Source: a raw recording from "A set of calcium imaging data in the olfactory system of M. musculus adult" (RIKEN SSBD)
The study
In vivo two-photon GCaMP imaging of the adult mouse olfactory system (sensory neurons, their axon terminals in glomeruli, and mitral/tufted cells), comparing activity during nasal airflow and during odors at several dilutions.

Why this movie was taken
It is one trial of a concentration series, with butyric acid, 'Hex' and blank trials, made to compare activity across odors and dilutions. Here a living, tracheotomized mouse gets 'Hex' (hexanoic acid or hexanal; unsure which) at 1:300, read from the file label. GCaMP3 (brighter when calcium rises) is imaged in olfactory bulb mitral/tufted cells, inferred to be dendrites in glomeruli. Artificial sniffing, inferred, is one cycle per 0.6 s. Both panels show the same 509 x 24 µm strip, 0.66 µm per displayed pixel. Top: fluorescence, gray. Bottom: dF/F against the mean of 48-53 s, blurred by 4 µm: black no change, red +30%, yellow +80%, white +150% or more, blue -25%, cyan -50%. There are 207 frames, 0.106 s apart, each the mean of 3 scans, from 48.0 to 69.8 s of a 73 s recording. Odor onset was not recorded; about 55 s is inferred from signal timing in sampled trials of the series. Odor offset and sniff phase are unknown. Motion, bleaching and detector offset are uncorrected.

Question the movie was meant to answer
Does mitral/tufted calcium change around the inferred odor time, and if so where, when, in which direction, and with any relation to the sniff cycle?

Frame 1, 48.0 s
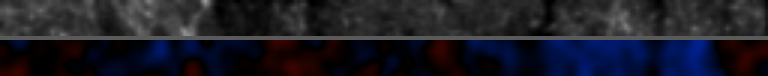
Mitral and tufted cells, the output neurons of the olfactory bulb, are at rest before the inferred odor time. Each usually sends one apical dendrite into a single glomerulus, where its tuft receives glutamate from sensory axons sharing one odorant receptor. Periglomerular and granule cells inhibit them, so odor can raise or lower their firing. Because the trachea is opened, breathing no longer drives nasal air; the artificial sniff does, and airflow alone can excite some sensory neurons, driving about half of glomeruli in other rodent imaging (PMC13116878). GCaMP3 reports calcium entering during spikes and synaptic input, but too slowly to resolve single spikes. The trial asks which glomeruli 'Hex' at 1:300 recruits or suppresses, and whether they follow the 0.6 s cycle.

The strip crosses several textured patches separated by darker gaps, probably the tufts of neighboring glomeruli, which in mice are typically 50-100 µm wide. At one end an outer tuft adjoins a brightly textured first tuft; toward the other lies an opposite-end tuft with flanking tissue beside it. Most patches lie near their baseline mean. Only the opposite-end tuft and its flanking tissue sit together about 8-10% below theirs, while the dark gap between them changes little. That suggests calcium varies by glomerulus even without odor, perhaps with sniff phase or spontaneous bursting. It need not mean inhibition: the reference averages five seconds, so these tufts may simply be between active moments. One frame cannot exclude noise or tissue motion.

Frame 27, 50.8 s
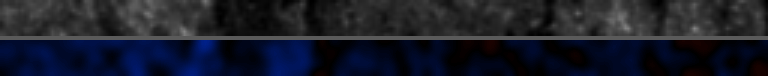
Without odor, the mitral and tufted cell tufts are not silent: their calcium rises and falls once every 0.6 s, the artificial sniff period, so airflow probably paces them. The outer and first tufts peak near 48.1, 48.7, 49.4, 50.0 and 50.5 s, with swings of only about 5-10% either side of their mean, and are low again now. The opposite-end tuft and its flanking tissue follow the same period, so their low state at 48.0 s was one trough of a cycle, not sustained inhibition. The broad middle region scarcely changes.

The tufts do not rise together. The flanking tissue and opposite-end tuft peak roughly 0.05-0.1 s after the first tuft, as expected if each receptor-specific set of sensory axons answers airflow at its own latency. So regular a rhythm is hard to explain by spontaneous bursting. Tissue motion explains little, because the texture stays in place and a shared movement would not produce a lag. Without a sniff record, the coupling remains an inference from timing. No glomerulus shows a lasting change before the inferred odor time.

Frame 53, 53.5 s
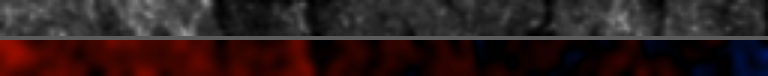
The mitral and tufted tufts keep cycling with the 0.6 s airflow period, each glomerulus at its own moment, which strengthens the case for sniff pacing. The outer and first tufts are high near 51.2, 51.7, 52.3, 53.0 and 53.5 s and low between, with similar size in each cycle. The small patch beyond the dim zone beside the first tuft runs early, about 0.1 s ahead of the first tuft, so at 51.2 s it is already falling. The flanking tissue and opposite-end tuft run late: now, with the outer and first tufts near +10%, they are still close to baseline.

Airflow probably excites each receptor-specific set of sensory axons at its own latency, with local inhibition helping to shape the fall. The current rise also reaches the dim zone, so out-of-focus dendrites may add to it. It is no larger than earlier swings and precedes the inferred odor time, so it is not evidence of an odor response.

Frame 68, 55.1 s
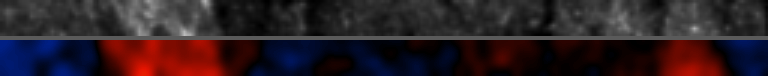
Mitral and tufted cells in two separate glomeruli are now raising their calcium out of step with the sniff rhythm, a candidate for the start of the odor response. The first tuft and the opposite-end tuft pass through one more ordinary cycle, slightly low at 54.6 s, near +6-9% at 54.8 s and back at or just below baseline at 55.0 s. At 55.1 s both climb to about +15-20%, brighter in places, when the ordinary rhythm would still keep the first tuft low.

The outer tuft, which normally moves with the first, shows what the unperturbed cycle looks like: it shares the 54.8 s rise and is now about 8% below baseline. The increases largely stop at the tuft borders, which argues against motion or a general brightness change. Odor probably adds glutamate release from receptor-matched sensory axons in these two glomeruli. The outer tuft's dip could be lateral inhibition, but equals its ordinary sniff-related lows. The timing fits the inferred onset, but only persistence over later cycles can rule out one strong sniff.

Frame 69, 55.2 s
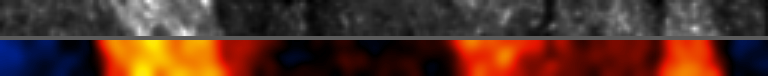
Odor-driven excitation is probably now building in the mitral and tufted cells, with a third glomerulus joining the first two. The first tuft climbs from about +20% to +60% in 0.1 s, far beyond the modest swings seen before, and the opposite-end tuft reaches roughly +45%. A middle tuft in the intervening region was near baseline at 55.1 s and jumps to about +35-50%, while its raw fluorescence also brightens. So steep a rise in a slow reporter suggests that many dendrites in that tuft received input or fired almost together.

Its start, about 0.1 s later, fits a glomerulus-specific latency: in other work, glutamate input to glomeruli excited by the same odorant begins at different latencies (PMC8059884). Local inhibition could also delay it. The tissue between it and the opposite-end tuft rises only weakly, and the outer tuft stays below baseline, so the drive remains selective. An unusually strong sniff is less likely but not excluded until later cycles.

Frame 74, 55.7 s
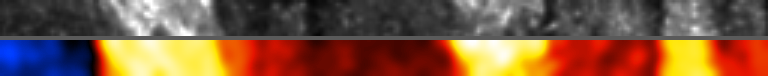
Odor-driven excitation now dominates three glomeruli, whose mitral and tufted cells hold high calcium for about one sniff cycle, making an odor response much likelier than one strong sniff. Calcium jumps most steeply by 55.3 s. The opposite-end tuft then levels off near +90%, while the late-starting middle tuft keeps climbing, briefly passes the first tuft at 55.5-55.6 s and reaches about +110%, with a core near +140%. Late recruitment therefore need not mean weak drive. The first tuft levels off and rises again at 55.7 s, as expected from the next sniff, although GCaMP3's slow decay also helps sustain the signal.

The outer tuft instead misses its expected sniff peak near 55.3 s and sinks to about -15%. Lateral inhibition through periglomerular or granule cells could do this, but so could loss of airflow-driven input: in other work, calcium suppression in mitral and tufted cells almost always came with less glutamate input (PMC8059884). A fourth patch, at the far edge, turns from slightly low to about +30%. The weaker rise between tufts may be modest local activity or out-of-focus dendrites. The opposite changes argue against a uniform brightness shift.

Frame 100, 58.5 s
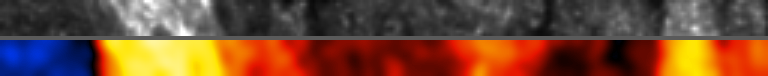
Airflow continues to pace the excited glomeruli, and excitation spanning more than four sniff cycles makes one strong sniff very unlikely. The first tuft's calcium swings between about +90% and +125% every 0.6 s, so sensory input to its mitral and tufted cells probably arrives anew with each pulse; GCaMP3 decay alone could not produce this. The opposite-end tuft eases from about +95% to +75%, and from 56.7 s its small peaks fall in the first tuft's troughs, although before odor it followed that tuft by less than 0.1 s. Odor therefore seems to shift its timing, perhaps through changed sensory input or inhibition.

The middle tuft peaks near +120% at 55.9 s, then fades to about +85% by 56.8 s and +45% by 58.1 s. Receptor adaptation, presynaptic inhibition of sensory terminals or local inhibition could explain this selective decline; uniform odor loss would not. The tissue flanking the opposite-end tuft falls from about +30% to less than +10%, also peaking in the first tuft's troughs. The small patch beyond the dim zone stays raised and ends sharply at a dark gap, so its rise is probably its own. The outer tuft remains about 15% low and its sniff swings shrink to a few percent, as expected if it loses airflow-driven input or is inhibited.

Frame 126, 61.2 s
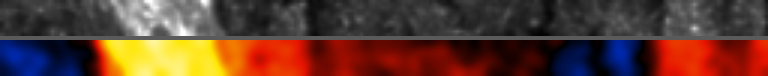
The first tuft's mitral and tufted cells are still strongly driven with every airflow pulse, while the other excited glomeruli lose calcium at different rates. The first tuft swings between troughs near +70-85% and peaks that slip from about +110% to +95%, so its sensory axons probably still receive odor. The middle tuft sinks from about +40% to +25% by 59.4 s and is close to baseline by 61.2 s. The opposite-end tuft drops from about +75% to +55% by 58.9 s, ripples between +40% and +60% with peaks in the first tuft's troughs, then eases toward +35%.

The middle tuft's early loss is more likely adaptation or growing inhibition than an insensitive receptor outlasted by the odor: in single trials of this series the same tuft holds its calcium longer at 1:2700 and fades faster at 1:100. In other work, high-sensitivity glomeruli are the ones whose output most often shrinks at higher concentrations, probably through inhibition (PMC11908152).

The tissue flanking the opposite-end tuft sinks to just below baseline from 58.9 s, but returns close to it once per sniff, so a small pulsed input probably survives on a falling mean. Its earlier rise may have given way to inhibition or weaker drive. The outer tuft stays about 15-19% low until it lifts toward -8% at 61.2 s.

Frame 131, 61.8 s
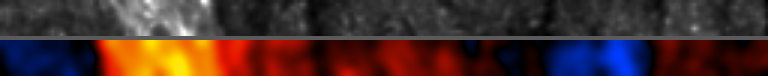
The excited glomeruli lose much of their calcium together within one sniff cycle, so a shared drop in odor-driven input is now likelier than separate adaptation in each. The first tuft falls from about +90% at 61.3 s to +50% at 61.7 s, a trough far below its previous ones near +70%. The small patch beyond the dim zone weakens too. The opposite-end tuft holds near +35% until 61.4 s, then sinks to less than +10% by 61.8 s, as does the far-edge patch. A drop this quick in a slow reporter suggests their mitral and tufted cells lost most of their drive.

The odor may be ending, about 6 s after the response began. The sniff rhythm continues beneath the fall: at 61.8 s the first tuft, the small patch and the broad middle region recover slightly, probably with the next airflow pulse.

Tissue flanking the opposite-end tuft instead deepens to about -15 to -20% as that tuft fades. If inhibition from that tuft caused the dip, it outlasts the excitation; reduced airflow-driven input is an alternative. The outer tuft begins to recover, now cycling between about -5% and -13% instead of holding near -15%.

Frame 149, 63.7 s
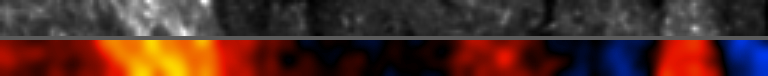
The first tuft's mitral and tufted cells settle into a strong, even sniff rhythm, probably because each airflow pulse still delivers sensory input on top of a weakened odor response. Their calcium peaks near +60% at 61.9, 62.5, 63.1 and 63.7 s and falls to about +25-30% at 62.2, 62.8 and 63.5 s, one cycle every 0.6 s. The outer tuft loses its suppression by 62.0 s and then swings up to about +10% with its neighbor, as expected if inhibition lifts or airflow-driven input returns.

The opposite-end tuft touches baseline at 62.3 s, then is re-excited in separate pulses: about +30% at 62.6 s, +10% at 62.9 s, +33% at 63.1 s and +15% at 63.6 s. Its peaks again follow the first tuft by about 0.1 s instead of filling that tuft's troughs, so its timing before odor has returned. Release from inhibition, an offset response or renewed airflow input could explain its rebound. The middle tuft climbs from slightly low to about +15-20% in the same late phase. The tissue flanking the opposite-end tuft is lowest at 62.3 s, near -20 to -25%, then partly recovers with each pulse. The far-edge patch sinks to about -15% and stays there, through inhibition or lost input.

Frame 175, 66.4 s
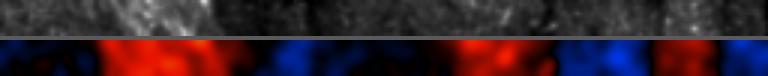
Mitral and tufted cells across the strip keep rising and falling once per 0.6 s cycle, most strongly in the first tuft, as expected if airflow pulses drive their sensory axons. The first tuft peaks near +60% at 64.3, 64.9, 65.5 and 66.1 s and falls to about +25-30% between. These swings are about twice as large as before odor, relative to the same baseline, so its response to airflow may have gained strength, or residual odor adds to it.

The middle tuft continues its re-excitation: its peaks grow from about +25% to +34%, and its troughs from near +9% to +15-20%. Having been lost during the strong response and then regained, it fits recovery from adaptation or lifted inhibition, though an offset response is possible.

The opposite-end tuft swings between about +15% and +40%, in the same late phase. Its flanking tissue moves with it, from 10-18% below baseline to within about 5% of it, so this tissue still receives each pulse on top of a lowered mean, suggesting inhibition or reduced input. The outer tuft swings around a level just above baseline.

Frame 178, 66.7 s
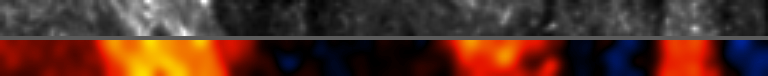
A new volley of sensory input, one more airflow pulse, now excites mitral and tufted cells across the strip, and these closely spaced samples show the order among glomeruli. The outer and first tufts start together at 66.5 s; the first then climbs from about +35% to +57% by 66.6 s and levels off near +60%. The opposite-end tuft, at its lowest at 66.5 s, climbs to about +35% by 66.7 s, while the middle tuft gains mainly in the last 0.1 s, also toward +35%.

Such staggered rises, all within half a sniff cycle, fit glomerulus-specific latencies, and match the order of the early and late tufts seen before odor. The tuft texture stays in place, so motion explains little.

The tissue flanking the opposite-end tuft stays near -15% until 66.5 s, then largely returns to baseline. Bleaching cannot reverse this fast, so its low calcium mostly reflects inhibition or weak drive that this pulse partly overcomes. The far-edge patch remains low.

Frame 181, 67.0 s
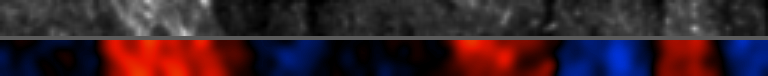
The sensory volley is now ending, and the mitral and tufted cells lose calcium in roughly the order they gained it. The first tuft falls from about +60% at 66.7 s to +33% by 66.9 s, then flattens near +27%, while the outer tuft drops from mildly raised to slightly below baseline. The opposite-end and middle tufts hold near +35-38% until 66.8 s and fall afterward, to just below +20%. This lag fits glomerulus-specific timing within a sniff and argues against a simple brightness change or motion, though either could add a little.

The first tuft's low, peak and low from 66.4 to 67.0 s span one 0.6 s cycle, in keeping with sniff coupling. Its fall may largely reflect GCaMP3 decay after drive stops, so active inhibition is not required.

The tissue flanking the opposite-end tuft sinks again to about -10 to -16%, so the pulse lifted its low state only briefly. Renewed inhibition or weak drive between pulses could explain this.

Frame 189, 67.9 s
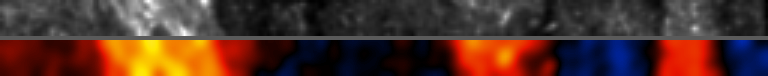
The glomeruli follow two more airflow cycles in the same order, so the pacing of their mitral and tufted cells by sniffing survives the odor response. The first tuft climbs from about +27% at 67.0 s to +60% by 67.3 s, drops to +26% at 67.6 s and reaches +62% by 67.9 s, matching the 0.6 s cycle. The outer tuft moves with it, from below baseline to mildly raised.

The middle and opposite-end tufts lag. They stay low at 67.2 s and again near 67.7 s, when the first tuft is already climbing or about to, then rise to about +35% by 67.4 and 67.9 s. The flanking tissue follows this later timing, recovering partly with each pulse. Differences in sensory-axon latency, shaped by local inhibition, probably set the order. Motion or a general brightness change would not readily produce this repeated lag.

The first tuft's troughs stay above its pre-odor mean and its swings are about twice their pre-odor size, so residual odor or a lasting gain in airflow response may persist, with incomplete GCaMP3 decay contributing.

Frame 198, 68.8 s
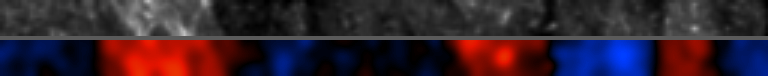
The glomeruli complete another airflow cycle, and their mitral and tufted cells again take turns in the same order. The first tuft falls from about +62% at 67.9 s to +28% by 68.2 s, regains roughly +56% at 68.4-68.5 s and is near +25% again at 68.8 s, 0.6 s between matching states.

At 68.3 s the order is clearest: the first and outer tufts are already recovering, while the middle and opposite-end tufts reach their lows, near +15%. The small patch beyond the dim zone runs earliest, dropping to about -11% by 68.1 s and returning to baseline by 68.3 s. Sensory axons there probably receive or answer each pulse sooner.

The tissue flanking the opposite-end tuft swings between about -5% and -20% without reaching baseline. It probably still receives pulsed input on top of lasting inhibition or reduced drive. Bleaching is an unlikely cause of the low mean, because the same tissue ends near its baseline in the blank trial of this series.

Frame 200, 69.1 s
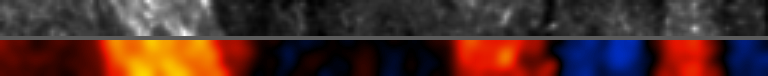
Another airflow pulse recruits the glomeruli in the established order, so sniff timing is still paced reliably 14 s after the inferred odor onset. By 69.0 s, mitral and tufted cells of the first tuft jump from about +25% to +43%, and the outer tuft climbs from slightly below baseline to just above it. The middle and opposite-end tufts are still easing down to about +15%. By 69.1 s they turn upward too, toward +30%, while the first tuft reaches +58%. For one sample, then, early and late glomeruli move in opposite directions, which a shared brightness change could not produce.

The lag of somewhat under 0.1 s probably begins in the sensory axons, through receptor sensitivity or position in the nasal airflow. Tufted cells lead mitral cells within a sniff in some studies (PMC10904487), so the mix of dendrites sampled in each tuft could also contribute, but imaging under artificial inhalation found their timing largely overlapping (PMC6597857).

The tissue flanking the opposite-end tuft turns upward with the late group, from about -15 to -20% toward -10 to -14%: each pulse still reaches it weakly or against inhibition. The dim rise in the gap beside the first tuft may be out-of-focus signal from that tuft.

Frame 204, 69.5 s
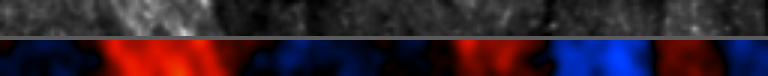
The airflow pulse now passes, and mitral and tufted cells lose calcium in the same staggered order, so latency differences shape both the rise and fall of each glomerulus's activity. The first tuft drops from about +58% at 69.1 s to +26% by 69.4 s, and the outer tuft from mildly raised to slightly below baseline. The middle and opposite-end tufts instead peak at 69.2 s, near +36% and +33%, then fall to about +10-13% by 69.5 s. By then the first tuft has stopped falling and the small patch beyond the dim zone is easing up from its low, perhaps as the next pulse begins.

The tissue flanking the opposite-end tuft recovers to about -8% at 69.2 s, then sinks to -17 to -21%, keeping step with the late group. Its pulsed input probably rides on lasting inhibition or reduced drive.

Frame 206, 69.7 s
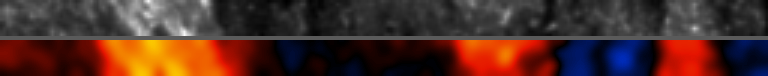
The next airflow pulse excites the glomeruli on schedule, and their mitral and tufted cells keep the same order. The first tuft makes most of its gain early, from about +27% to +49% by 69.6 s, then nears +55% about 0.6 s after its last high state. The outer tuft crosses from slightly below baseline to mildly raised alongside it. The middle and opposite-end tufts gain less at first and more in the last 0.1 s, reaching about +33% and +28%, consistent with later sensory input.

The flanking tissue joins this late phase: it stays near -14 to -18% at 69.6 s, then recovers unevenly, with a narrow zone near baseline between two parts still about 10-15% low. The same division shows in earlier cycles, so the tissue probably contains two groups of dendrites with lower calcium, separated by a strip that is less suppressed.

Nearly 15 s after the inferred odor onset, raised tufts and low flanking tissue still follow the sniff rhythm. Residual odor or lasting circuit change could maintain these offsets; baseline drift is less likely, since the blank trial of this series ends near baseline.

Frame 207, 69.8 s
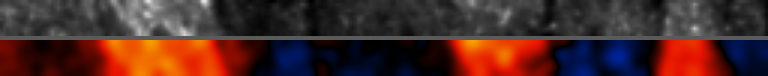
The early glomeruli are already losing calcium while the late ones hold, so the end of the movie catches the airflow pulse partway through the sequence. Mitral and tufted cells of the first tuft ease from about +55% to +45%, the outer tuft begins to slip, and the small patch beyond the dim zone drops to about -7%. That patch has dipped early in each recent cycle, near 68.1, 68.7 and 69.4 s, so its fall probably reflects early loss of drive. The middle and opposite-end tufts are still at or near their peaks, about +35% and +31%, as their later sensory input predicts.

The flanking tissue also reaches its high point for the cycle, about -8%, with its two low parts still separated by a less suppressed strip.

Over the trial, a glomerulus-specific rise from 55.1 s fits an odor response, with suppression in some tissue, while a 0.6 s rhythm consistent with sniffing paces the tufts before, during and after it. Without an odor or sniff record, what sustains the late offsets stays open.

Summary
Mitral and tufted cells receive glutamate from receptor-matched sensory axons in glomeruli, while local interneurons can inhibit them. In this trial their tufts already cycled every 0.6 s before odor, by about 5-10% either side of the mean, probably driven by airflow: a small patch led, then the outer and first tufts, then the opposite-end tuft and its flanking tissue. From 55.1 s calcium rose steeply in three glomerulus-like patches. The middle tuft started about 0.1 s late but reached about +120% at 55.9 s, much like the first tuft, while the outer tuft fell to about -15% and nearly lost its sniff swings. The responses then diverged: the first tuft pulsed between about +70% and +125%, the middle tuft faded from 56 s, and the opposite-end tuft declined with its small peaks shifted into the first tuft's troughs. Most excitation dropped together at 61.3-61.8 s, when odor input was probably ending. The outer tuft recovered by 62.0 s, and the opposite-end and middle tufts rose again from 62.5 and 63.1 s. From then on all of them pulsed every 0.6 s in their original order, the late group about 0.08 s behind the first tuft. Tissue flanking the opposite-end tuft stayed low but pulsed.

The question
Largely answered. Calcium clearly changes just after 55 s: three strong, bordered increases and an opposite decrease in the outer tuft, far beyond the earlier fluctuations and lasting about ten sniff cycles. The 1:100 and 1:2700 trials show strong increases in the same three tufts and a decrease in the outer tuft at nearly the same time. The blank trial lacks these large responses, but is not flat: from about 55.6 to 61 s its first tuft averages about +15% and its flanking tissue about -10 to -14%, so the delivery itself, or a trace of odor, contributes. Activity follows the sniff period throughout, with consistent lags between glomeruli before and after odor; the same 0.6 s period in other trials points to the pump rather than the animal's breathing. Odor timing and sniff phase were still not recorded. Late offsets are unlikely to be bleaching, since the blank ends near baseline. Calcium decreases cannot separate inhibition from lost airflow-driven input.

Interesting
First, the outer tuft falls and loses its sniff swings as its neighbor is excited, and recovers by 62.0 s as that excitation weakens. Lateral inhibition is possible, but in other work suppression of mitral and tufted calcium nearly always accompanied reduced glutamate input (PMC8059884). Confidence: high in the opposite changes, low in mechanism. Test: image glutamate input and calcium together, with and without GABA receptor blockade, while activating the neighboring glomerulus optogenetically.

Second, the middle tuft starts late, fades early and rises again after 63 s. It lasts longer at 1:2700 and fades faster at 1:100, which fits adaptation or inhibition that grows with concentration better than an insensitive receptor. Confidence: high in the time course, low in cause. Test: record odor concentration, vary odor duration, and image sensory terminals alongside mitral and tufted cells.

Third, the opposite-end tuft and flanking tissue follow the first tuft by less than 0.1 s before and after odor, but by about 0.2-0.3 s during it. Odor therefore seems to shift their sniff phase; changed sensory latency, inhibition or the mix of dendrites could be responsible. Confidence: fairly high in the shift, low in its source, given small ripples and the frame interval. Test: faster, sniff-triggered imaging in repeated odor and blank trials, using terminal sensors and separately labeled mitral and tufted cells.

